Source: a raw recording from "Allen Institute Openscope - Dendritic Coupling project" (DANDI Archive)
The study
Awake head-fixed mice, free to run on a wheel, watch Gabor-patch sequences and natural movies whose habitual patterns are violated in later sessions. Two depths of visual cortex are imaged at once, to ask whether coupling between apical dendrites and somata depends on how well visual input matches predictions.

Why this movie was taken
It is one excerpt of many sessions, not chosen for its content. Female mouse 621602 (Rbp4-Cre;Camk2a-tTA;Ai93, 168 days old), lateromedial visual area; layer 5 pyramidal neurons express GCaMP6f (brighter when calcium rises). Two-photon; left panel nominally 25 µm deep, aimed at apical dendrites; right panel 361 µm, aimed at cell bodies. Bright cells may ghost at the same spot in the other panel (crosstalk). Movies: 'Touch of Evil' forward 0.7-9.7 s; 'worms' reversed 10.7-19.7 s; 'Touch of Evil' reversed 20.7-29.8 s, reversed then forward 30.8-39.8 s, forward then reversed 40.8-42.6 s (clip ends); 1 s blanks between. Recorded running speed is 0 throughout. Recorded at 11.2 Hz, three frames averaged into one (about 0.27 s; 160 frames, 42.55 s). Motion-corrected and denoised by the authors; fixed, narrow contrast set separately per panel, gamma 0.7. Scale not recorded.

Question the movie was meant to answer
Does calcium signal change in either plane during the clip, where and when, and does any change relate between planes or to the movies and their playback direction?

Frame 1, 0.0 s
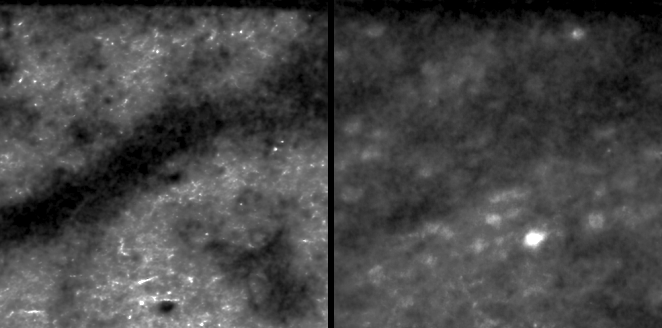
Layer 5 pyramidal neurons span the cortex here: their somata lie deep, and each sends an apical dendrite up to a tuft near the pia. In general, feedback and other long-range inputs reach the tuft, while the basal and perisomatic region receives more feedforward and local drive. Strong tuft input can trigger dendritic calcium spikes that promote burst firing, and somatic spikes can back-propagate upward. The experiment asks whether this coupling shifts when a movie matches or violates what the mouse has learned to expect.

GCaMP6f reports calcium at both depths. In the superficial plane, fine dendritic segments and puncta, perhaps tuft branches in cross-section or spines, stand out from dense labelled neuropil; the broad dark diagonal band is probably a surface blood vessel. In the deep plane, one soma far outshines its neighbours. A dimmer one forms a ring, as expected when GCaMP is excluded from the nucleus, and several others barely rise above the neuropil.

The first movie starts at 0.7 s, so this is a pre-stimulus state in a stationary mouse. The brightest soma may be firing, or may simply carry high resting calcium or much indicator; one frame cannot distinguish these. Nor can it show which dendrites belong to which somata.

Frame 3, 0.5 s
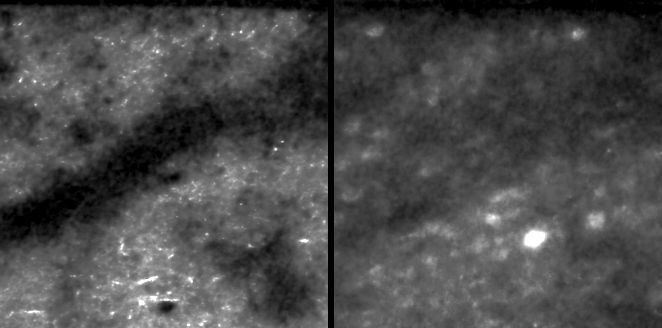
Calcium rises at about the same time in a few layer 5 neurons and in one patch of the tuft plane, while most of the population stays near its starting level. By 0.5 s the brightest soma has brightened further, its saturated core spreading to fill more of the cell. This supports new spiking on top of a high baseline, rather than a static difference in indicator level. A distant soma near the edge of the deep plane also brightens.

In the superficial plane, a cluster of elongated dendritic segments brightens between 0.3 and 0.5 s, together with a short segment that lies apart from the cluster on the same side of the vessel. They do not lie at the bright soma's position, so crosstalk from it is unlikely. They could reflect tuft input or back-propagating spikes; the coincidence does not show that these dendrites belong to those somata.

The isolated segment is already close to its peak in a frame that covers about 0.54–0.80 s, so its rise probably began just before the movie could have driven it. The activity is therefore probably spontaneous or left over from earlier input. Almost nothing dims in the tuft plane as these segments brighten, so a focus shift is a poor explanation there.

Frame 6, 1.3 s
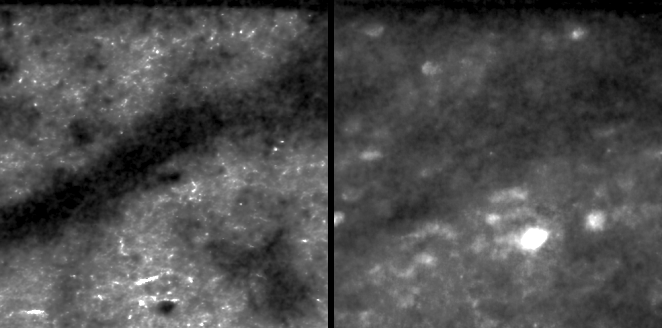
The tuft plane and the deep plane reach their strongest joint activity around the start of the first movie. About twenty dendritic segments, nearly all in one patch on one side of the vessel, brighten together and peak at 0.8–1.1 s, while the far side of the vessel does not join in. In single layer 5 neurons of mouse V1, calcium transients usually spread through the whole tuft (PMC6974354), so this patch may be one neuron's tuft, or a few overlapping ones, lighting as a unit; the movie cannot trace the branches.

In the deep plane the brightest soma keeps gaining calcium, its saturated area growing through 1.1–1.3 s, and the neuropil around it brightens too. A neighbour peaks at 0.8–1.1 s and is slightly dimmer by 1.3 s, and a soma near the far edge rises and fades. Another rises at the field's side, and by 1.3 s a ring-shaped soma and several fainter cells have brightened.

A small dendritic cluster beside the vessel lights up later, at 1.1–1.3 s. It lies close to the matching position of a brightening deep structure, so crosstalk is possible there. The tuft signal shows gains and almost no losses, so it is not a focus shift. The changes at 1.1–1.3 s fit a visual response, but the event was under way before onset and one presentation cannot separate the two.

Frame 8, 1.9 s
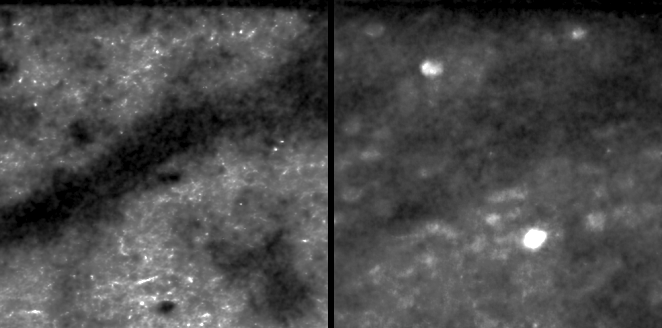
Most of the layer 5 activity is winding down in both planes, while one soma takes the opposite course. The ring-shaped cell across the dim zone from the brightest soma jumps by 1.6 s and stays high at 1.9 s, probably because a new burst of spikes let calcium in. Over the same interval the brightest soma's saturated core shrinks a little, its neighbour dims stepwise and the edge soma fades into the neuropil, as expected when firing slows and calcium is cleared.

In the superficial plane, the small cluster beside the vessel largely fades by 1.9 s and the elongated segments dim. A burst of activity shared by tufts and somata may be ending, although a small axial shift could add to the common dimming. The newly active soma casts no obvious ghost at its matching superficial position, so crosstalk looks weak there. Its late rise could be tuning to this part of the movie or spontaneous firing.

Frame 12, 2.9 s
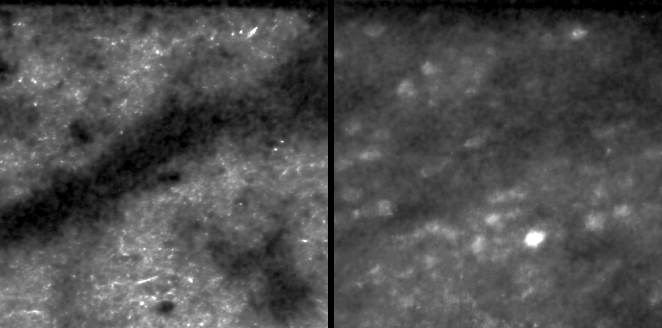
A second set of layer 5 neurons switches on as the earlier one falls silent. The ring-shaped soma loses most of its signal stepwise from 1.9 to 2.9 s, with no new rise, so its burst was brief and the cell is now clearing calcium. The brightest soma's saturated core keeps shrinking, so its firing has probably slowed too.

By 2.7 s an elongated structure in the dim zone brightens. By 2.9 s a soma beside the fading ring cell, one near the opposite side and others flanking the brightest cell have risen as well. Because these rises are scattered and coincide with falls elsewhere, a focus shift is a poor explanation for all of them.

In the superficial plane, one dendritic segment beyond the vessel lights up abruptly at 2.9 s. A deep soma lies near its matching position but does not brighten comparably, arguing against a ghost from below. The shared timing could reflect common input, perhaps a movie feature about 2 s after onset, but cannot link this dendrite to any soma.

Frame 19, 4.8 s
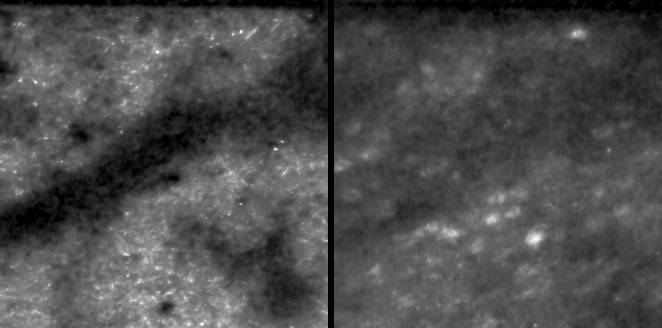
A brief second wave of calcium passes through layer 5 and then dies away. At 3.2 s a soma at the edge of the dim zone brightens sharply together with a thin structure beside it, and another soma across the dim zone rises with them. All have lost most of this signal by 3.7 s, which fits a short burst of spikes followed by GCaMP6f decay. The thin structure may be a dendrite of that soma or part of a neighbour.

The tuft segment across the vessel that lit at 2.9 s peaks at 3.2 s and has also lost most of its rise by 3.7 s, so it follows nearly the same course as these somata. A faint remainder stays level afterwards; this says little about slow calcium, because the denoising spreads a weak trace of each burst about 2.7 s before and after it. The elongated cluster also settles to a lower level by about 4 s. The soma active at 3.2 s casts no ghost onto the dark vessel above it, so crosstalk there is weak.

By 4.8 s the brightest soma has dimmed further, whereas a few nearby cells stay bright or rise slightly. With the movie still playing, this turnover could be stimulus selectivity or spontaneous firing.

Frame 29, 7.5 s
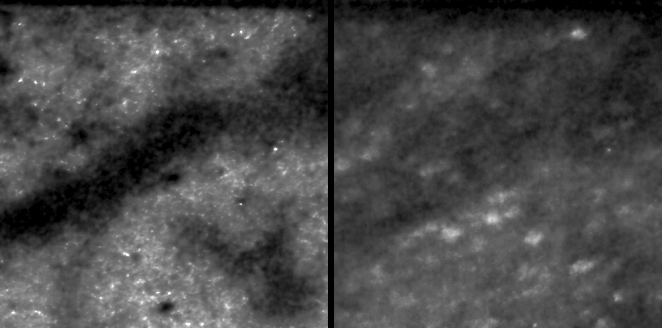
Layer 5 activity stays sparse and keeps passing between neurons, while the initially brightest soma continues losing calcium. It no longer dominates by 7.5 s, and this gradual fall over seconds suggests waning firing rather than a single spike burst decaying.

Other neurons fire separately. An elongated profile at the edge of the main group jumps at 5.1 s and rises again, more weakly, near 7.0 s. A soma at the deep field's edge is bright at 5.4–5.6 s and then fades, and two touching cells of the main group follow, one at 5.9 s and the other at 6.7 s. In a previously quiet region, a corner soma rises modestly and peaks near 7.0 s, and a second soma flashes more strongly, peaking at 7.2 s and already falling by 7.5 s. These probably report new spiking midway through the movie, but one presentation cannot show tuning.

The superficial dendrites show no surge like the one at movie onset, only a few weak puncta near 6.2–6.4 s. Several elongated and star-like branches are weaker at 7.5 s, but nearby dark gaps also change, so a small focus shift may contribute. The strongest new soma leaves no ghost in the dark zone at its matching superficial position, which again argues for weak crosstalk.

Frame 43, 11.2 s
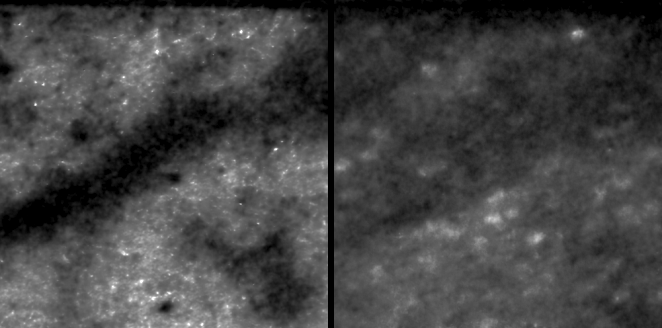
Near the end of the first movie, two widely separated layer 5 neurons that had already been active fire again in what are probably brief, strong bursts. The ring-shaped soma that fired at 1.6–1.9 s surges between 8.8 and 9.4 s, stays high at 9.9 s and has lost most of its signal by 10.7 s. The corner soma, modestly active near 7.0 s, starts slightly earlier, peaks with it at about 9.4 s and is close to baseline by 10.2 s. An edge soma follows, peaking at 10.2 s during the blank, when a main-group soma also rises a little.

Both strong rises begin before the movie ends at 9.7 s, so they are not offset responses; the edge soma could be one. Spontaneous firing or a late scene would explain the first two equally well. The second movie brings no population-wide rise by 11.2 s.

The tuft plane is active at the same time. One dendritic segment is bright from 9.1 to 9.6 s, another flashes at 9.4 s and a third at 9.6–9.9 s, all in the patch that lit at the start of the first movie; the first of them was strongly active then too. None lies above a firing soma and the brightest soma casts no ghost, so these are probably real dendritic signals. Their timing overlaps the somatic bursts, but it cannot assign them to those cells.

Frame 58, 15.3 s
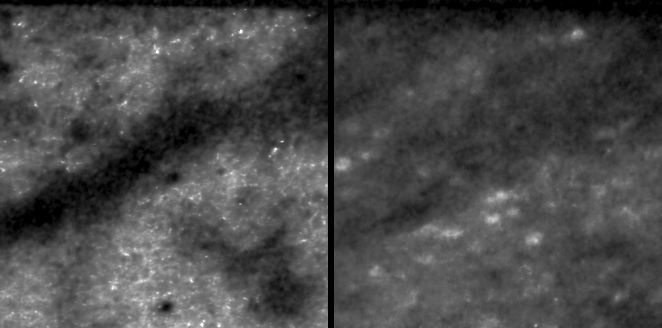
Layer 5 stays quiet through the first four seconds or so of the second movie, with no population-wide response and almost no tuft events, until a few neurons gain calcium near 15 s. One soma in the quiet zone away from the main group fades after 11.8 s and is nearly lost in the neuropil by 12.6 s, while the previously bright group changes little. Around 15.0 s one member of the main group rises, and a soma at the deep field's edge, the one that peaked in the last blank, brightens by 15.3 s, probably from new spiking. An elongated profile beside that group strengthens faintly from about 13.5 s, but so slow a creep need not be calcium entry, since it could be drift or smoothing over time.

In the tuft plane, one dendritic punctum on the main group's side of the vessel begins to flash at 15.3 s, close in time to the edge soma but far from it. A pair of puncta near the vessel changes little. Dark gaps narrow or newly appear and a dark streak sharpens in the deep plane, so slow axial drift probably explains many gradual changes. The edge soma's sudden rise is harder to explain that way, but one presentation cannot tie it to the movie.

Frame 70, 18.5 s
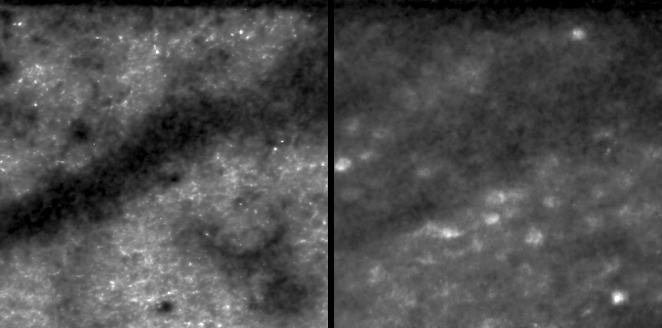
Layer 5 firing becomes strong but stays confined to a few neurons as the second movie nears its end. Between 15.8 and 16.3 s, the soma at the deep field's edge and the elongated profile beside the main group jump together. Both stay high at 16.9 s and fall by 17.4 s, the elongated one more slowly, as expected for short spike bursts followed by calcium clearance. This profile also jumped at 5.1 s, so it is probably a firing cell, perhaps a soma with a proximal dendrite, and not just a structure drifting into focus. Shared input could synchronise the pair, but one coincidence cannot show it.

Two other somata follow in turn, both active earlier: one at another edge, which fired at 5.6 s, flares briefly at 17.9 s, and the corner cell that burst at 9.4 s ignites again by 18.5 s.

In the tuft plane, a single dendritic punctum flashes at 15.3–15.5 s and is gone by 15.8 s, before the somatic pair fires. No dendrite there surges at 16.3–16.9 s, so the planes do not visibly track each other during the strongest bursts. The corner cell casts no clear ghost in the dark patch above it.

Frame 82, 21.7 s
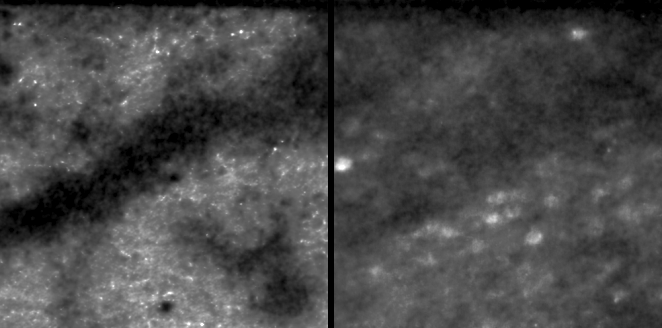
Layer 5 activity stays scattered as the second movie ends, then concentrates in one edge soma across the blank. Several somata rise together at 18.7–19.3 s: the corner cell is still bursting, the edge soma that fired at 16.3 s brightens again, two members of the main group rise, and a small soma below that group glows at 19.0–19.3 s and fades by 20.1 s. The corner cell's calcium falls sharply by 19.5 s.

The edge soma never fully clears. Still moderately bright at 20.1 s, it climbs at 20.3 s, saturates by 20.6 s, stays there until 21.4 s and is falling by 21.7 s, probably a longer run of spikes followed by calcium clearance. Its rise starts before the third movie begins at 20.7 s, so a response to that movie is unlikely, although the margin is only about one frame. Continuing spontaneous firing fits well, because the cell was already active; an offset response to the movie that ended at 19.7 s is also possible.

The tuft plane shows no surge matching the edge soma and no obvious ghost of it. Some puncta fade there and a dark patch deepens gradually, which could be slow axial drift. The third movie evokes no population-wide response in its first second.

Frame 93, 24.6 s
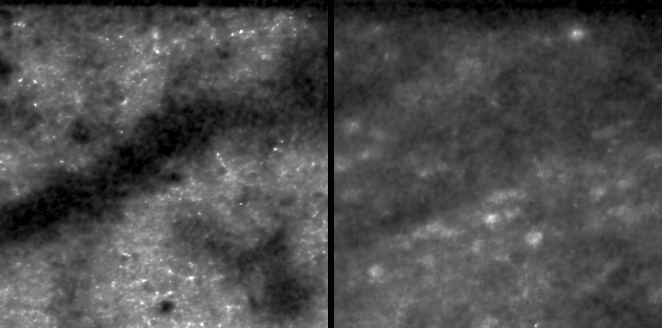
Layer 5 enters a quiet stretch in the first four seconds of the third movie: the last burst clears and no strong new one replaces it. The edge soma loses most of its excess calcium by 22.2 s and is only a faint profile by 24.6 s. The fast part of this fall suggests that spiking stopped abruptly. The weak tail after it is not good evidence for residual spikes, because the denoising leaves a faint shoulder for about 2.7 s on either side of any burst. A small soma far from it, toward the opposite corner, also fades by 22.7 s.

Only one cell goes the other way. A soma below the main group brightens slightly and gradually, most clearly at 24.6 s, which could be low-rate firing or slow axial drift.

The tuft plane shows no surge. A thin dendritic segment sharpens, while neighbouring branches blur and small dark gaps emerge, so drift probably explains much of this. The reversed movie therefore has no obvious population-wide effect in either plane so far.

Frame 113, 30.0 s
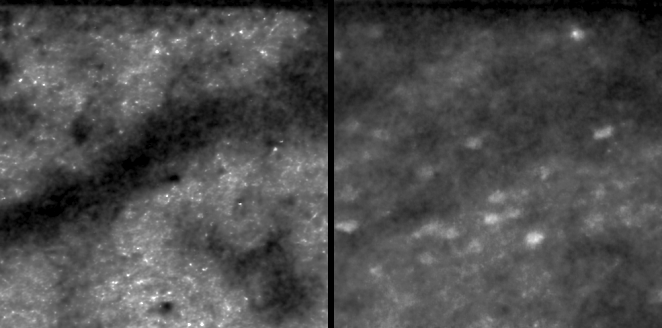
The neuron that was brightest at the start of the recording breaks the quiet with what is probably a brief spike burst, late in the reversed movie. Its soma gains a little at 25.2 s, saturates at 27.0–27.3 s and has lost most of the extra signal by 28.1 s, while its neighbours stay near their earlier levels. After its early decline this cell had simply been quiet; it was not lost from the plane. No ghost of it appears at the matching tuft position, and no dendrites there surge with it.

Around movie offset, three separated cells brighten together and peak at 30.0 s: an elongated profile in the quiet zone, a nearby soma that had also risen at 2.9 s, and a soma at the deep field's edge. Other deep cells do not dim as these rise, so a focus shift is a poor explanation and shared input is possible. The elongated profile is stronger from about 28.9 s, but its main jump comes at 29.7–30.0 s. That is too close to the movie's end at 29.8 s to say whether the firing began before or after it. In the tuft plane, one dendritic punctum across the vessel brightens modestly at the same moment.

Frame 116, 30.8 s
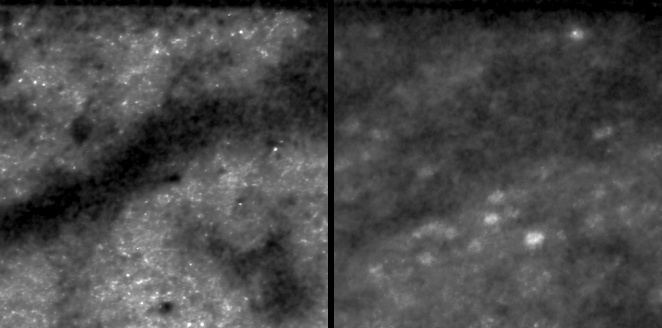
Calcium drops in the few layer 5 cells that had risen around movie offset, leaving the population quiet through the blank. The soma in the quiet zone fades in steps and merges with the neuropil by 30.5 s, and the elongated profile loses most of its signal over the same half second before levelling off. Both declines fit GCaMP6f decay after brief spiking. The edge soma is almost gone by 30.2 s. That is quick, but another edge cell's brief burst in this recording clears about as fast, so brain movement is not needed to explain it. The main group's bright somata barely change, which also argues against a large focus shift.

The tuft plane shows no broad loss; its main puncta persist and only the punctum that rose at 30.0 s dims, so the planes track each other weakly if at all. The brief shared rise could be an offset response or spontaneous firing. The fourth movie is only now starting, too soon to judge a response.

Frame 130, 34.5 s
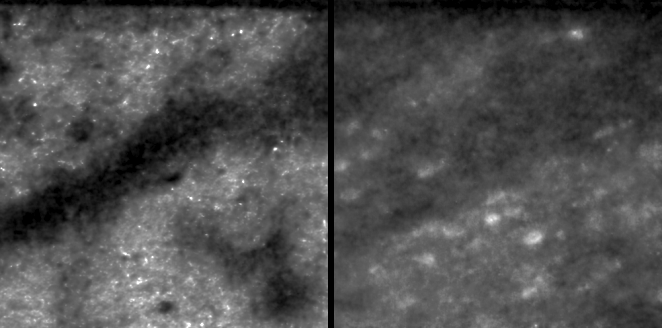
Two layer 5 neurons in and beside the main group fire what are probably overlapping spike bursts, one to two seconds into the fourth movie. The brighter soma is the neuron that burst at 27.3 s and dominated the start of the recording. It starts rising by 31.8–32.1 s and saturates by 32.6 s. The second, at the group's flank, rises modestly by 32.6 s and saturates by 33.2 s. Both lose most of the added signal by 34.0 s, consistent with spiking stopping and calcium being cleared. The staggered onsets but similar fall could reflect partly shared input. The brighter cell burst about 6.3 s into the third movie but about 1–2 s into this one. If both open with the same reversed frames, that difference argues against a reliable stimulus-locked response.

The tuft plane shows neither a surge matching these bursts nor a ghost of either soma. At 34.3–34.5 s, though, several scattered dendritic puncta begin to brighten, just as a soma below the group emerges. Its gradual changes, dark gaps and slowly stretching deep profiles included, are probably partly axial drift.

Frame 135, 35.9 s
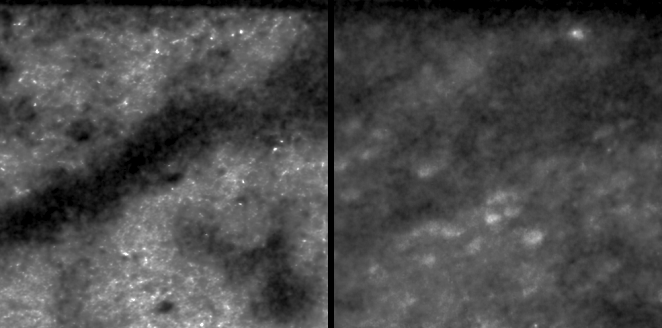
A short burst in one layer 5 neuron coincides with a brief flash of scattered dendrites in the tuft plane, about four seconds into the fourth movie. The soma lies in the quiet zone, apart from the main group. It brightens by 34.8 s, saturates at 35.1 s, is clearly falling by 35.3 s and is back at its starting level by 35.9 s. So short a rise and fall fits brief calcium entry and GCaMP6f decay, with little sustained firing afterward. The main group's bright somata stay nearly steady, so a focus shift cannot easily explain the flash.

In the tuft plane, about nine puncta on both sides of the vessel peak at 34.8 s, one frame before the soma, and have mostly faded by 35.3 s. They gain signal while nothing there dims, so they are not simply drifting into focus. Both planes also brighten faintly and almost evenly, by about a tenth, which could be shared neuropil calcium or a change in light level. The puncta are too widespread to be assigned to this neuron, and the dark vessel above it shows no ghost.

The soma below the group, which had just emerged, fades from 34.8 s with the rest. Nothing here links the event to the movie's direction.

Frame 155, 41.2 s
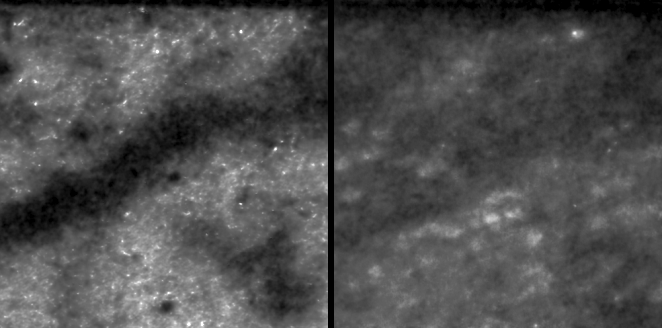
Layer 5 neurons fire in a relay of what are probably short bursts during the last part of the fourth movie, and dendrites light in their own sequence over the same seconds. One main-group soma rises at 37.5–37.7 s and is back down by 38.3 s. A star-shaped soma in the dim zone beside the group lights up by 37.7 s and falls by 38.5 s, when a speckled, thin structure near it is brightest, perhaps its dendrite or a neighbour's. By then two somata at separate deep edges have surged, one to saturation; both have lost most of their extra signal by 39.3 s. The corner cell that burst at 9.4 and 18.5 s peaks next, at 39.3–39.6 s, and vanishes by 40.4 s.

In the tuft plane, one punctum flashes at 37.5–38.3 s, one at the field edge at 38.0–38.5 s and a third at 38.3–38.8 s. During the blank, two puncta across the vessel brighten at 39.9–40.1 s, one of them staying raised, and a short segment at the field's margin flares at 40.1–40.4 s and fades by 41.2 s. None matches an active soma's position, so crosstalk is unlikely; edge motion could contribute only at the margins. Tuft and soma activity overlap in time but cannot be paired. The sequence fits scene selectivity or spontaneous firing, and 0.4 s into the fifth movie shows no population-wide response.

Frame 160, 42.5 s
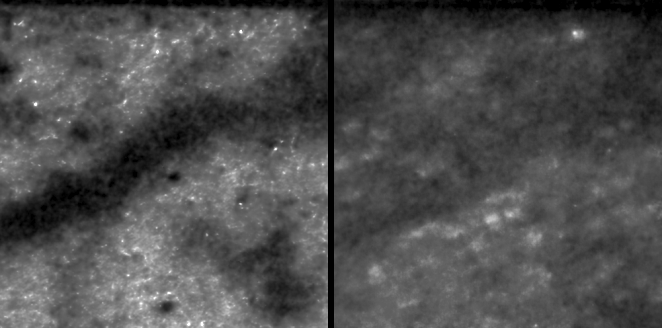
One layer 5 neuron in the main group gives what is probably a brief spike burst about a second into the fifth movie, while the rest of the population stays quiet. Its soma is steady through 41.5 s, brightens abruptly at 41.7 s, stays high at 42.0 s and is back near its starting level by 42.3–42.5 s, as expected for rapid calcium entry followed by GCaMP6f decay. The same cell fired at 5.9 s, about five seconds into the first movie. The soma touching it barely changes, so a focus shift is an unlikely cause.

The tuft plane shows no matching surge or ghost, although a punctum across the vessel that brightened in the last blank begins to rise again by 42.5 s. Several other puncta and faint deep profiles soften gradually, probably partly from axial drift.

If this movie opens with the same forward frames as the first, the ring-shaped soma that surged about 0.9 s into that one does not visibly repeat its response. The cell active now was silent at this lag in the first movie and fired later in it. That weakens a reliable stimulus-locked explanation, but two presentations with different starting activity cannot rule out scene selectivity or an effect of playback direction.

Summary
Layer 5 pyramidal neurons receive local and feedforward drive near the soma and long-range input at the apical tuft. GCaMP6f reports calcium entering either compartment, mostly through spiking at the soma. In this stationary mouse the strongest event came around the first movie's start: about twenty segments in one patch of the tuft plane brightened together at 0.5–1.3 s while the brightest soma, a neighbour and the neuropil around them rose. The brightest soma then declined over several seconds as others took over: a ring-shaped cell at 1.6–1.9 s, a scattered set at 2.9 s and an edge cell at 3.2 s. Later came separate, probably brief bursts, near 5.1, 7.2, 9.4, 16.3, 18.5, 21.1, 27.3, 32.6, 35.1, 38.5 and 42.0 s, most clearing within about a second. Many were repeats by the same few cells. Quiet stretches intervened, notably 12–14 s and 22–26 s. Smaller tuft events followed at 2.9, 9.4, 15.5, 34.8, 38 and 40 s. Slow axial drift probably explains many gradual changes, and smoothing over time adds a faint shoulder about 2.7 s long before and after each burst.

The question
The movie answers this partly. Calcium clearly changes in both planes: abruptly in scattered somata (2.9, 18.5, 35.1 and 41.7 s) and in dendritic segments (0.8, 2.9, 9.4, 34.8, 38 and 40 s). Coupling between planes is suggestive but unresolved. Dendrites and somata were active together at 0.5–1.3, 2.9, 9.4, 34.8–35.1 and 37.5–38.8 s, whereas strong somatic bursts at 16.3, 21.1, 27.3 and 32.6 s had no visible tuft partner, and no dendrite can be assigned to a soma. In mouse V1, nearly all tuft events are also seen at the soma while about 40% of somatic events fade before the tuft (PMC6974354), which would fit unpartnered somatic bursts. Strong bursts left no clear ghost, so crosstalk seems minor. No movie onset, offset or direction evoked a repeatable population-wide response. The early event apparently began just before onset, and strong bursts came at different lags in different movies. One or two presentations cannot separate scene tuning, expectation and spontaneous firing.

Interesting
1. The brightest soma was saturated for about three seconds, dim from about 8 to 24 s, then saturated again at 27.3 and 32.6 s before dimming. It keeps its position throughout, so it probably switches between active and quiet periods, perhaps with arousal. I am confident in the bursts, less so in the slow baseline, because drift could contribute. Long recordings with pupil tracking and an inert structural marker would test it.

2. Tuft events took two forms: a tight patch lighting as a unit at 0.8 s, and single puncta flashing alone, as at 2.9 and 15.5 s. Since branch-specific events made up less than 3% of tuft transients in V1 (PMC6974354), a lone punctum may be the only part of an active tuft that crosses the optical section, rather than a local dendritic spike. The events are fairly certain, their origin is not. Sparse labelling with volumetric imaging of one traced neuron would distinguish these.

3. The corner cell burst near the end of three of the four complete movies (9.4, 18.5 and 39.6 s), 8.7 s into the forward movie and 8.8 s into the reversed-then-forward one. If those two share their final frames, this could be a late-scene response, but it also fired near the end of a different movie and stayed silent in the third. Confidence is low, since the pattern was noticed afterwards. Many repeats of each movie, compared with shuffled trials and darkness, would test it.

